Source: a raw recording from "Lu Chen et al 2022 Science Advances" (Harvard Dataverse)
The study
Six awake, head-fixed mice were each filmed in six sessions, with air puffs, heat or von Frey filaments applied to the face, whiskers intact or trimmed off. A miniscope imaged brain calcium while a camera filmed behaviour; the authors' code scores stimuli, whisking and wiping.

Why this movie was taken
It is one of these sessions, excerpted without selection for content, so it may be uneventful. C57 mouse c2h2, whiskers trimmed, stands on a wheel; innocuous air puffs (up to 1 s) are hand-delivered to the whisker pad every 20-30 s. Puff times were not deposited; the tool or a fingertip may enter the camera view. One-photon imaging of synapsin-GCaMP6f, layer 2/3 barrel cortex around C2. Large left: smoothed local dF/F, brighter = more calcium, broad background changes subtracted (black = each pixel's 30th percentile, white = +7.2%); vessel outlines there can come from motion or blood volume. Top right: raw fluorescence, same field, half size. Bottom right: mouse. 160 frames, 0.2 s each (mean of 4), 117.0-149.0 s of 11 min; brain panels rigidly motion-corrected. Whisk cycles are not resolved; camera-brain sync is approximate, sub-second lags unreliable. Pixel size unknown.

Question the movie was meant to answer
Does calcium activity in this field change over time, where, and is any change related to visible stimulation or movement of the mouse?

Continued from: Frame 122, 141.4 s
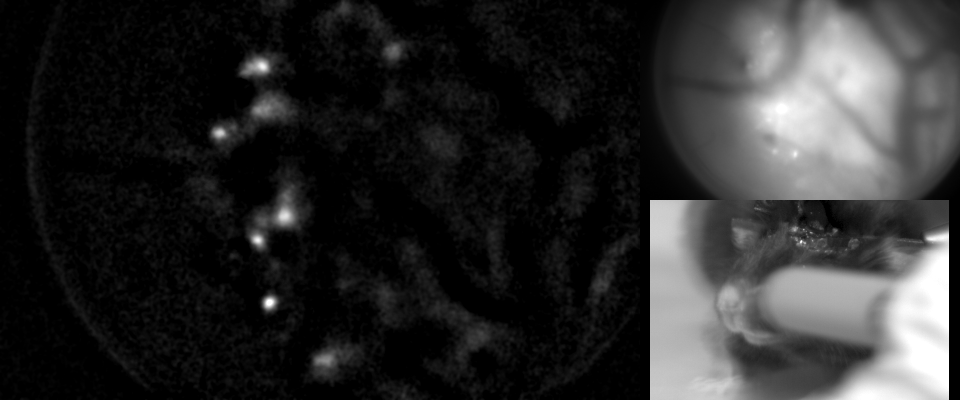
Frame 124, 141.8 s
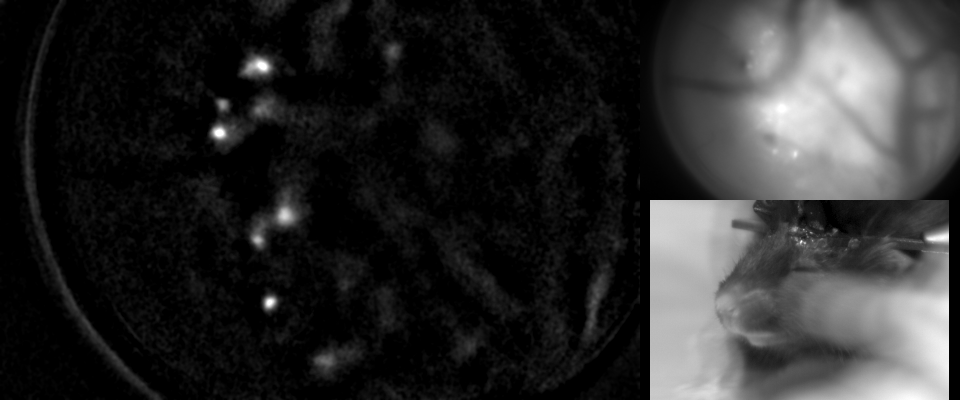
The mouse holds its lids shut and starts to part them as the experimenter's object withdraws, while layer 2/3 again responds at only a few compact sites. At 141.6 s the object's upper edge has dropped clear of the upper eye, yet only fur lies there, so the lids are closed; at 141.8 s a dark slit shows above the blurred object. This confirms lid closure rather than occlusion, through a trigeminal reflex or a startle. The whisker pad looks rounded and furrowed and the ear is drawn back, suggesting facial-muscle tone, but neither contact nor a puff is visible.

Above the horizontal vessel, one source climbs to saturation by 141.6 s and holds, and a small spot next to it, absent before the reaction, becomes distinct by 141.8 s while a neighbouring patch dims. Selective spiking probably explains this, possibly driven by facial input or arousal, though the first cell began rising before the face clearly reacted. Sources below the vessel persist or weaken.

Raw fluorescence across the field reaches its highest level of the excerpt at 141.6 s, then falls by about 2%. That brief peak accompanies the reaction, but strong body movement peaks around it too. The brighter edge rim marks some displacement, so the tiny new spot needs caution.

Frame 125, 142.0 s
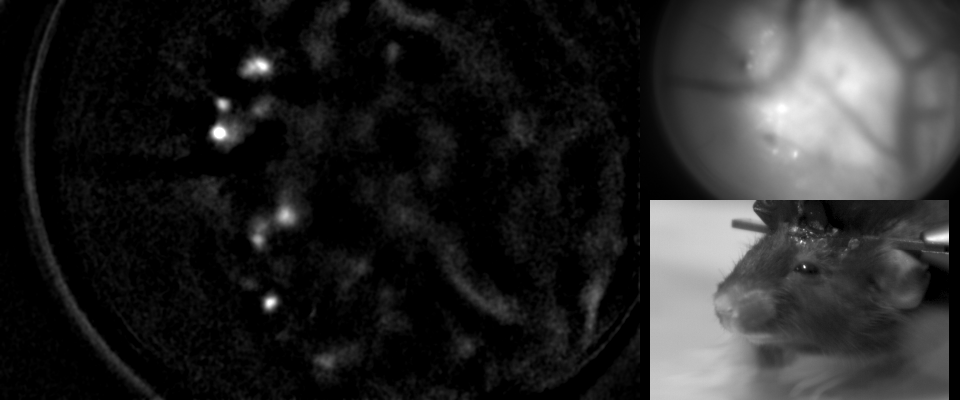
The mouse is reopening its eye as the experimenter's hand clears the face, while layer 2/3 shows no added burst of compact sources. About half of the eye's open area is exposed at 142.0 s with nothing in front of it, so the lids are still narrowed and the blink has lasted at least 0.6 s. A reflex blink or startle fits; a puff or touch remains likely from the timing but unseen.

The ear forms a narrow, drawn-back cup, as after the first reaction, and the mouth's pale rim softens, suggesting the facial response is easing although the pad stays rounded.

Above the horizontal vessel, the saturated neuron holds and the small spot beside it strengthens, making a real neuron more likely. Sources below the vessel weaken slightly, consistent with slower firing. Different compact sources brightened here than around the first blink, so the two reactions do not yet point to a fixed set of responding cells. Bands sharpen along the diagonal vessel and the horizontal vessel looks slightly darker, which displacement or blood-volume change could produce without spiking.

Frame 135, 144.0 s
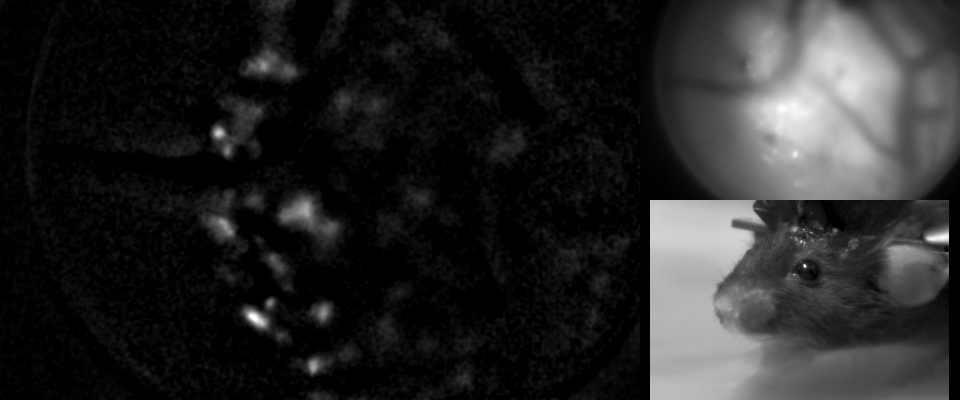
Layer 2/3 recruits a new local group of neurons about 2 s after the mouse's blink. Below the horizontal vessel, one compact source fades while an elongated source beside it emerges by 143.4 s and nears the top of the range at 143.8-144.0 s. Both are visible together, so brain shift alone cannot explain the handover. Nearby, a single spot gives way to a broader patch, and several other sources strengthen, while the saturated neuron above the vessel dims only after about 143.0 s. Raw fluorescence across the field falls by about 3% meanwhile, so this group stands out against a fading broad signal.

This delay is long for a direct response to touch near 141.4 s. Stepping or lasting arousal is more plausible: the eye is fully open by 142.4 s, the paws keep changing position and the near ear broadens, probably rotating outward, though spontaneous turnover remains possible.

The horizontal vessel darkens and widens to a peak at 143.4 s, and it dims in raw fluorescence by several percent. The shadow peaked about 1.5 s after the first blink as well, and now about 2 s after the second, which fits a delayed blood-volume response to cortical activity or arousal. It may shade the diffuse patches.

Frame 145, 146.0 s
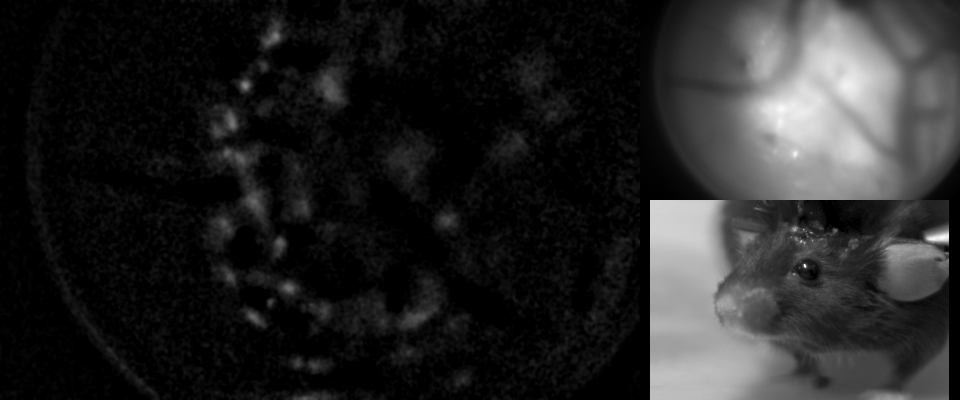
Layer 2/3 activity becomes weaker and more dispersed while the mouse keeps stepping, with no hand, tool or blink to suggest new stimulation. The elongated source that neared the top of the range dims from about 144.4 s, and the broad patch above it breaks up by 145.4 s. Their decline over 1-2 s probably reflects tapering spikes, followed by GCaMP6f decay. Meanwhile, a compact source beside the diagonal vessel emerges at 144.6 s, peaks around 145.4-145.6 s and remains visible at 146.0 s. It outlasts changes in the edge rim, so a newly firing neuron is plausible.

The forelimbs appear and disappear between 144.4 and 146.0 s, and the dark edge of the trunk shows again behind the far ear, so the mouse is still shifting its body. As it moves, raw fluorescence across the field climbs back by about 3% even though the brightest compact sources fade. Movement thus goes with a diffuse rise here without simply increasing every source.

The horizontal vessel's shadow lightens over about 1.5 s from its peak at 143.4 s and stays near its usual moving level, the smooth recovery expected of blood volume. The small spots and curved patch at 146.0 s remain uncertain.

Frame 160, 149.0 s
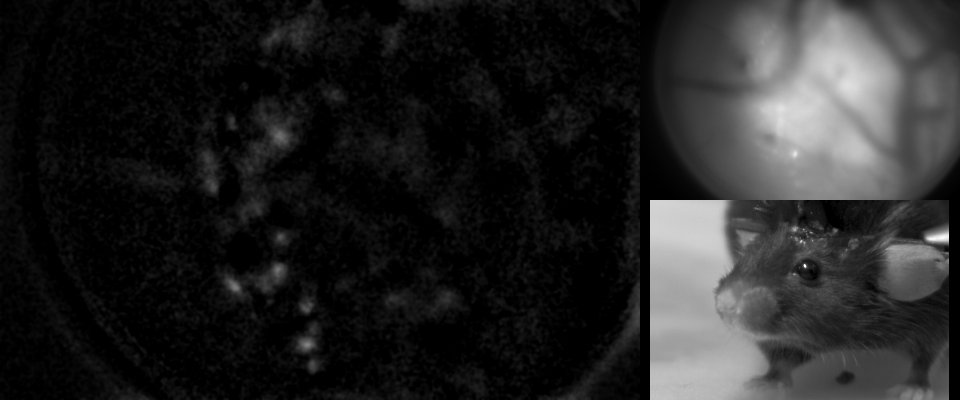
The mouse stops stepping by about 147.0 s, and the broad fluorescence of the field falls as it did at the earlier rest, while single layer 2/3 sources keep turning over. Raw fluorescence drops by about 8% from 146.0 to 149.0 s. Lower arousal and less movement-related neuropil calcium would explain it, though focus or blood signals could add to it. The source beside the diagonal vessel weakens by 147.0 s. Below the horizontal vessel, a compact source with a weaker partner sharpens from a faint patch by 147.6 s, then dims by 149.0 s. A source above the vessel strengthens from 147.6 to 148.4 s while its neighbours hold position, making spiking convincing there.

The horizontal vessel again looks brighter than baseline in the local panel because the tissue beside it has dimmed; its shadow is shallow, consistent with less blood volume at rest.

No hand or facial reaction appears. Across this excerpt, two blinks about 20 s apart make two puffs likely, and the vessel shadow deepened after both. Yet the compact sources that rose differed between the two, and similar turnover occurred at rest, so a neuronal response to the puff itself remains undemonstrated.

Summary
In layer 2/3 of barrel cortex, facial afferents, ongoing circuit activity and movement-related arousal can all drive spiking, which GCaMP6f reports as calcium. Two signals run in parallel here. Compact, soma-sized sources took turns throughout: one dominated at 117.0 s, another from 120.6 s grew into a cluster until 125.5 s, others took over at rest (126-133.5 s), one stayed saturated from about 138.1 to 140.9 s, and a further group peaked near 144.0 s. Raw fluorescence across the whole field, which the local dF/F panel subtracts, followed the mouse's movement: up about 9% by 119.8 s, down at rest (lowest at 130-132.5 s), up again after self-initiated stepping at 135.3 s, and down once more after 147.0 s. The hand reached the face twice. Each time the lids closed (121.6 and 141.4-141.8 s), the ear drew back and the face tensed, and the horizontal vessel's shadow deepened about 1.5-2 s later (123.2 and 143.4 s).

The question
Calcium activity clearly changes over time. Compact changes cluster in a strip above and below the horizontal vessel, on one side of the diagonal vessel; the broad change covers nearly the whole field. The broad signal is related to movement: it averages about 6% higher when the mouse moves than when it stands still, and rises with no hand in view (135.3 s). Focus and blood signals may contribute to it. A link to stimulation is not shown at single sources. Two blinks about 20 s apart fit the puff schedule, and in other sessions of this study the tool's arrival is also followed by lid closure, so two puffs are likely though unseen. But the brightest source at the first blink predates it, rises at the second began before it, the two recruited mostly different sources, and turnover at rest was similar. The broad signal rose about 2% at both blinks, when the body also moved. Two events cannot exclude a weak, sparse response.

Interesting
First, the broad signal tracks movement while compact sources do not simply follow it. Running with whisking activates most layer 2/3 barrel neurons in other mice [PMC6565743], so neuropil calcium is plausible; but locomotion alone can change apparent fluorescence by about 1% in GFP-expressing mouse cortex [PMC12119086]. Confidence in the correlation is high, in its cause moderate. A calcium-insensitive channel and wheel speed would separate them.

Second, the vessel shadow deepened after both blinks, and once more at about 121 s, some 2 s after a vigorous body turn. Stepping from 135.3 s gave only a small change. This fits a delayed blood-volume response to cortical activity or arousal, as arteries dilate with locomotion in somatosensory cortex [PMC7556878]. Confidence is moderate, and it is not specific to the puff. Reflectance imaging with logged puffs and sham approaches would test it.

Third, sources stayed bright for seconds. From 138.1 to 140.9 s one source held still at saturation, suggesting sustained firing in a cell or tight pair. The brightest source of 120.6-125.5 s instead doubled in area and moved its centre, so it was probably two or more neighbours. Two-photon imaging would resolve them.

